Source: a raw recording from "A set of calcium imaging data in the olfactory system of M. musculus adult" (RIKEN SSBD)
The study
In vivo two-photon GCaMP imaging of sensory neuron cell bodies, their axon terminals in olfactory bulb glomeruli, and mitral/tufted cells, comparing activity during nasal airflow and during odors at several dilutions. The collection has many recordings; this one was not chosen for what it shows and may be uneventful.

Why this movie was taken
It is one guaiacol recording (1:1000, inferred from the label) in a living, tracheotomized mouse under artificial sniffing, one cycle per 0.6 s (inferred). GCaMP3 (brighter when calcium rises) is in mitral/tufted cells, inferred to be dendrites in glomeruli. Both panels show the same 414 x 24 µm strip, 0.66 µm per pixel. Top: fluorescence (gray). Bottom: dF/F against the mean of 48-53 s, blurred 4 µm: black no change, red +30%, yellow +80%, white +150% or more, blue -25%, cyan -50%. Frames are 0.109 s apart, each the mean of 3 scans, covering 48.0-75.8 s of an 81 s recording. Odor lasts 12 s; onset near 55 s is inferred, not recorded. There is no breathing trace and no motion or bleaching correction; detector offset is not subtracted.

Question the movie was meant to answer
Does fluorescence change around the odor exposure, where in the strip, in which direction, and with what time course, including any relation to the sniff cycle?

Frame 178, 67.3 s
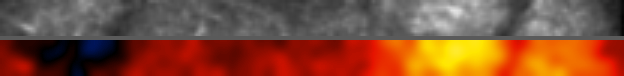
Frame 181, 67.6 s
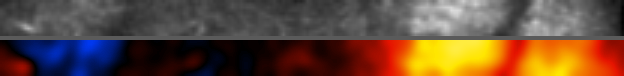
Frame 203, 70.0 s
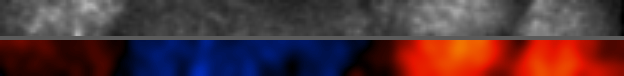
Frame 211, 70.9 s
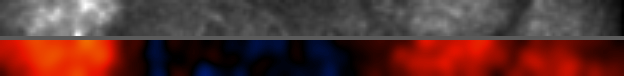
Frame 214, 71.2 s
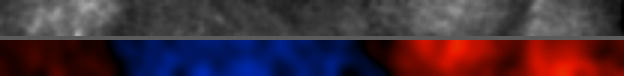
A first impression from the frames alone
Sniff bursts grow after odor end, which simple odor clearance does not predict. Seen: after the low at 67.6 s, successive peaks are about +2% (67.9 s), +19%, +29% and +36% (69.7 s), then hold near +35-40% to 75.8 s. Pre-odor peaks were about +10%. Inference: clearing guaiacol should give the largest burst first and then a decline, as in the late glomeruli, whose calcium falls over the same seconds. Growth followed by a plateau fits better with recovery from adaptation or inhibition into a state of raised airflow gain. An alternative that keeps residual odor is that sensory neurons recover from adaptation faster than the odor clears. A slow focus change could also scale the signal.

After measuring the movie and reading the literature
Sniff signals rebound stronger after odor ends
In four of four recordings of one small strip of mouse smell centre, one patch went quiet for about a second after a 12-second smell stopped, then pulsed with each sniff about 1.6 to 1.7 times more strongly than before the smell until the movie ended, while the patch beside it pulsed more weakly; the cause is untested.

The cause is the weak point, so it comes first. Nothing here measures odor at the nostril, sensory axons or a blank valve, and the phase test I hoped would tell air from odor did not: after odor the left territory's pulses come 0.06-0.07 cycle later, but an odor-driven glomerulus on the right shifts similarly, and the lag between them is nearly unchanged in 4 of 4 movies.

What is seen is solid for one field. The left territory pulses with each artificial sniff before odor. Guaiacol drives it strongly. When the odor response ends it dips for about a second, then its pulses return at 1.64-1.72 times the pre-odor amplitude and hold until the movie stops, in 4 of 4 recordings and in each quarter of the territory. The neighbouring territory's pulses fall to 0.51-0.70 of baseline in 4 of 4. The two late glomeruli decline over the same seconds.

The first reader called this growing bursts. Peaks do rise, but in three recordings pulse size nears its plateau within about one or two cycles, and the later rise of the peaks is the floor coming up. FOV2_1 really grows over about four cycles. After 70 s there is no further growth.

Could processing make this? Averaging three scans changes constant simulated pulses by only 12%. The excerpt hides the last 5 s but creates no trend. Baseline choice and black level cancel in amplitude ratios. Image shift is at most 0.7 pixel at the plateau, though up to 1.45 during the silence. Focus or a uniform flow change would not give opposite signs next door. Indicator nonlinearity is harder to dismiss: at matched mean fluorescence the pulses are only 1.13-1.32 times larger, so part of the gain may come from the higher calcium floor.

I favour recovery from a brief inhibition or adaptation into raised airflow response, at about 40%. Residual guaiacol with recovering receptors is close, at about 35%: the late glomeruli stay raised, and one keeps odor-phase modulation that does not clearly fall in two of four movies. Against it, the left territory's mean is nearly flat while both late means fall in 4 of 4.

The nearest paper opened, PMC13066794, already reports persistent, odor-inverted aftereffects in mouse glomeruli. The neighbour fits that rule. What remains is narrower: a territory that is excited, silenced and then raised, measured sniff by sniff beside one that falls. The probable source paper could not be read and may plot these trials. One odor, one field and apparently one mouse support no wider claim.

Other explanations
1. Residual guaiacol, with sensory neurons recovering from adaptation: about 35%. For: R1/R2 stay raised to 76 s; R2 keeps odor-like phase and in 2/4 movies steady modulation; L itself responds to guaiacol. Against: L mean is flat while R1/R2 means fall in 4/4; FOV2_1, with most late R2 modulation (0.100), has the smallest L amplitude (0.215), n=4 and confounded with order. A saturated or adaptation-balanced L could still be flat. Not excluded.

2. Supralinear GCaMP3 magnifying unchanged bursts on a higher calcium floor: about 15%, and probably a contributor. At matched mean (near 0) during recovery, L amplitude is only 1.13-1.32 times pre-odor (0.175 vs 0.133; 0.182 vs 0.141; 0.159 vs 0.139; 0.161 vs 0.143), against 1.64-1.72 at plateau. So part of the gain rises with the floor. Against as sole cause: matched-mean amplitude exceeds the pre-odor value in 4/4, and M at 67.9-69.1 s has mean -0.04 with amplitude halved in FOV2_3 and FOV2_4.

3. Valve or flow change at odor end: about 7%. A uniform change should not raise L and lower M (4/4); territory-specific flow tuning is untested.

4. Focus, motion, bleaching, averaging or excerpting: about 3%. Repeats in 4/4, same pixels, opposite sign nearby; sampling control varies 12%.

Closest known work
NEAREST OPENED: PMC13066794 (passages read; iScience 2026). Mitral/tufted dendrite imaging in mouse glomeruli: post-odor responses are anticorrelated with odor responses and persist. Same: glomerulus-specific aftereffects; M (excited, then suppressed) fits. Differs: L is excited, silenced, then raised again; passages read give no per-sniff amplitude under artificial sniffing. Left as new: opposite change of sniff-locked amplitude in two adjacent territories, in one field.

PMC6597857 (opened in part): artificial inhalation; 9.5% of superficial tufted cells respond to clean air; small transients right after odor attributed to incomplete clearance, which supports rival 1.

PMC3578271 (opened in part): transient OFF responses in juxtaglomerular neurons, not sustained sniff locking.

PMC4585128 (opened in part): 30 s odor reduces later odor responses for minutes; opposite sign, odor test.

PMC6397952 (opened in part): M/T cells signal concentration decrements or increments.

PMC8474650 (opened in part): M/T adaptation to repeated pulses.

PMC8059884 (opened in part): inhalation-linked glutamate input, some slow return after offset.

PMC5719977 (opened; terms searched gave no relevant passage): background adaptation of mitral cells, from abstract.

PMC3761593 (odor afterimage, Patterson 2013): not in the open collection, title only.

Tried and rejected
Phase as proof of airflow drive: rejected by my own control, since R2 shifts too. The drift-free phase deviation (-0.073 to -0.084 cycle) is real in 4/4 but does not separate air from weak odor. A one-cycle step in all trials: rejected, FOV2_1 takes about four cycles. Growth over many cycles after 70 s: rejected, slopes of post peak-to-trough -0.0084 to +0.0005/s. Uniform airflow increase: not compatible with M. Exponential fit of offset decay failed in FOV2_5; assumed taus 0.3, 0.5 and 0.8 s were used, and drive-recovery detail depends on that choice. The recording after 75.8 s is not in the movie.

